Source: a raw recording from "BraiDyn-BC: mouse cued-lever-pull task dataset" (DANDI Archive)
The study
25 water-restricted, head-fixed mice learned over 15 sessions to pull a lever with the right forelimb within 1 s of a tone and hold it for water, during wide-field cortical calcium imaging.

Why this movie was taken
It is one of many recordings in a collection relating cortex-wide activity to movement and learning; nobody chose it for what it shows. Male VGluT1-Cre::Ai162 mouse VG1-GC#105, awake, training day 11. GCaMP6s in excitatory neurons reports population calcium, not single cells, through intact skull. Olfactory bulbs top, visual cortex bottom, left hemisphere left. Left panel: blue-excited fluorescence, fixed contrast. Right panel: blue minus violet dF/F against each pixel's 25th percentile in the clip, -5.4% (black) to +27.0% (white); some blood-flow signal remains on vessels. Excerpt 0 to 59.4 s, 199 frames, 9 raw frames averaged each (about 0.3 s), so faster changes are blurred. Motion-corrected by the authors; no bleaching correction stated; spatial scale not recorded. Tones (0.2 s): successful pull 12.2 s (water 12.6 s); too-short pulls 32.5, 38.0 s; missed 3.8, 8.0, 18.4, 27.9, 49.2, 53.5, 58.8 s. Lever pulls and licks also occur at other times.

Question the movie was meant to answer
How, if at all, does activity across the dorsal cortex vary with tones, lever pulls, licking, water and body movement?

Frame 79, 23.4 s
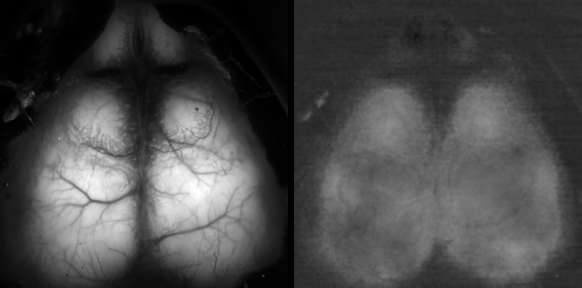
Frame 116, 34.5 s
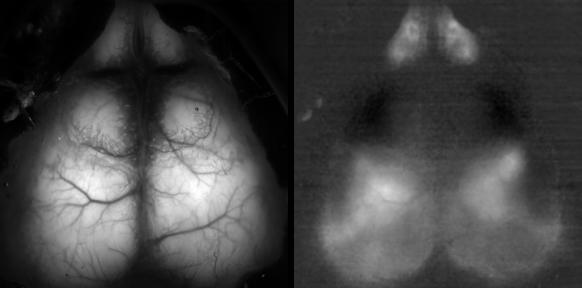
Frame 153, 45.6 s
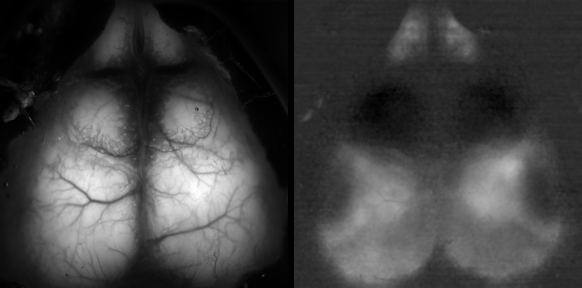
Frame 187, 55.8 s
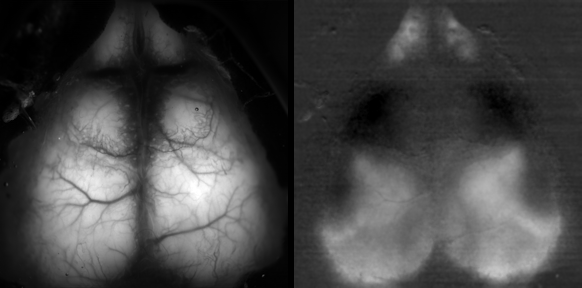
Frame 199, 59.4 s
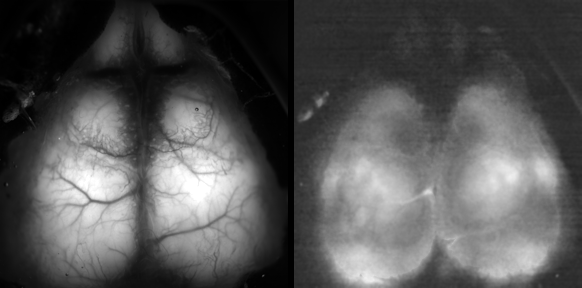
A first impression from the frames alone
The frontal dip moves laterally, sparing medial frontal cortex, in bouts with a lever pull late in the bout. In bouts with no pull or only an early one, the frontal dip includes medial patches (4.8, 15.0-15.6, 30.3, 45.6 s). At 20.1, 33.9-34.5 and 55.8 s the medial patches are spared or raised while lateral frontal cortex is low, more deeply at 34.5 and 55.8 s. According to the notes, these three bouts contain late pulls (19.6-20.2, 34.2, 55.0 s). Inference: renewed forelimb action may keep a medial motor zone excited while a lateral, perhaps orofacial, zone disengages as licking ends. A uniform hemodynamic undershoot would not readily predict a shift tied to pull timing. Only three cases exist, so chance is a real possibility.

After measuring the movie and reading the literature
Outer frontal cortex can dip without lever pull
As a mouse's movement bout winds down, the outer part of its frontal cortex sometimes drops below the inner part on both sides; in this clip that shift was larger around five late lever pulls, but two late pulls showed it weakly, it also occurred without a pull, and the link did not recur in five other movies.

The mouse in this movie enters repeated movement bouts in which hindlimb cortex brightens around or after lick contacts; frontal cortex leads it by roughly 0.9 s at peak correlation. The first reader noticed that the frontal fading takes two forms, and that is right. At 2.4, 4.8, 9.3, 15.3 and 24.9 s medial cortex is lower than lateral; at 20.4, 34.5 and 55.5 s lateral is lower by 3.4 to 4.0 points. The two zones share most of their variance, with larger lateral swings, but these three cases survive a correction for that, and the hemispheres agree (r=0.92). Violet signal does not carry the pattern; uncorrected blue does.

The rule that the lateral form marks bouts with a late pull holds only in part. Five late pulls are logged, not three. Three of five show the form strongly; the two that were missed or miscounted are weak. One of seven bouts without a late pull, at 51.0 s, shows it clearly.

Some evidence favours a link. The index change around the five late pulls exceeds that at matched times after licking in the other seven bouts, even gain-corrected (p=0.008). Against it, the peak index climbs through the clip, and detrending leaves p=0.057, or 0.19 gain-corrected. These are small post-hoc tests on bouts chosen after viewing.

The proposed mechanism, a medial zone kept excited by the forelimb, is not supported. Medial change does not differ from matched times (p=0.62); the lateral fall is larger but not significantly so (p=0.33). Before or at the 34.2 s pull the shift had begun, and 0.3 s averaging cannot order them further.

The map appears in both other movies of this mouse. On day 9, one of eight peaks lay near a pull, about the base rate; here four of five did, against a base rate of 77%. The link recurs in none of five other movies, though four offer little power.

What is seen: two bilateral frontal forms in one mouse, the lateral-low one not requiring a pull. What is untested: cause. Unlogged movement or state is my inference, at about even odds. The projection averages all depths and neurons, and a 60-s excerpt cannot separate pull from drift. The nearest opened paper shows orofacial suppression beside secondary motor excitation in a whisker-lick task; the source paper reports different recovery of motor areas after pulls. Only the within-bout switch remains as new.

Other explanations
1. Late forelimb action itself shifts the balance (first reader). About 20%.
FOR: all five late pulls are followed by a rise of 1.4-4.2; p=0.013, gain-corrected p=0.008 against matched lags.
AGAINST: medial activity is not higher than at matched times (p=0.62); weak at 2 of 5; present at 51.0 s without a pull; one rise had begun before or at the pull; 0 of 5 other movies.

2. Chance or slow drift, with bouts picked after viewing. About 25%.
FOR: one late-pull bout was counted as a comparison and another left out; time correlation 0.72; detrended p 0.057, gain-corrected 0.19.
AGAINST: gain-corrected time trend is not significant (p=0.12), and the matched-lag test survives. The bilateral map itself is not chance.

3. Blood flow, or a shared dip with a larger lateral gain. About 5% for the strong cases.
FOR: medial and lateral correlate 0.91 with slope 0.75, which does explain the weak 40.5 and 45.6 s cases; violet swings are strong in hindlimb cortex.
AGAINST: the strong cases survive gain correction, and the violet index is small and differently timed.

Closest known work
Nearest opened: PMC8285666 (passages). Wide-field imaging and recordings show transient suppression of orofacial sensorimotor cortex while adjacent secondary motor cortex is excited. Same: opposing neighbouring frontal zones. Differs: whisker-evoked, delayed licking, no lever.
PMC12307678 (opened, passages): same dataset; MOs and MOp recover differently after pulls; not sorted by late pulls.
PMC10255067 (opened, passages): ALM recordings during licking and forelimb pulling; mostly lick-responsive, no clear tuning map for the two movements; not wide-field.
PMC9671502 (opened, passages): wide-field imaging of self-initiated lever pulls; motor cortex inhibition seconds before pulls; no medial/lateral comparison in passages read.
PMC6859494, PMC10073205: abstracts only.
Left as new: only the within-bout switch between medial-low and lateral-low forms in one mouse, cause unknown. The search was limited to five queries on this topic plus one on licking offset, in open-access titles and abstracts.

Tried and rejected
Rejected: violet (blood-flow) source; display clipping; a shared dip with unequal gain as the whole account of the strong cases; dependence on one ROI placement (sign persists, size varies fourfold); pull proximity beyond base rate (three windows); all-pull effect in six movies.
Corrected on checking: I first read the index rise as due to faster lateral decline; neither component alone differs significantly, only their difference does. The time-trend rival also weakened after gain correction.
Not tested: whole sessions, face/body video, load and lick at full resolution, raw 30 Hz data. ROIs in other movies were placed by eye, not atlas-registered, least certain in other mice. Bout and peak windows were chosen by me.

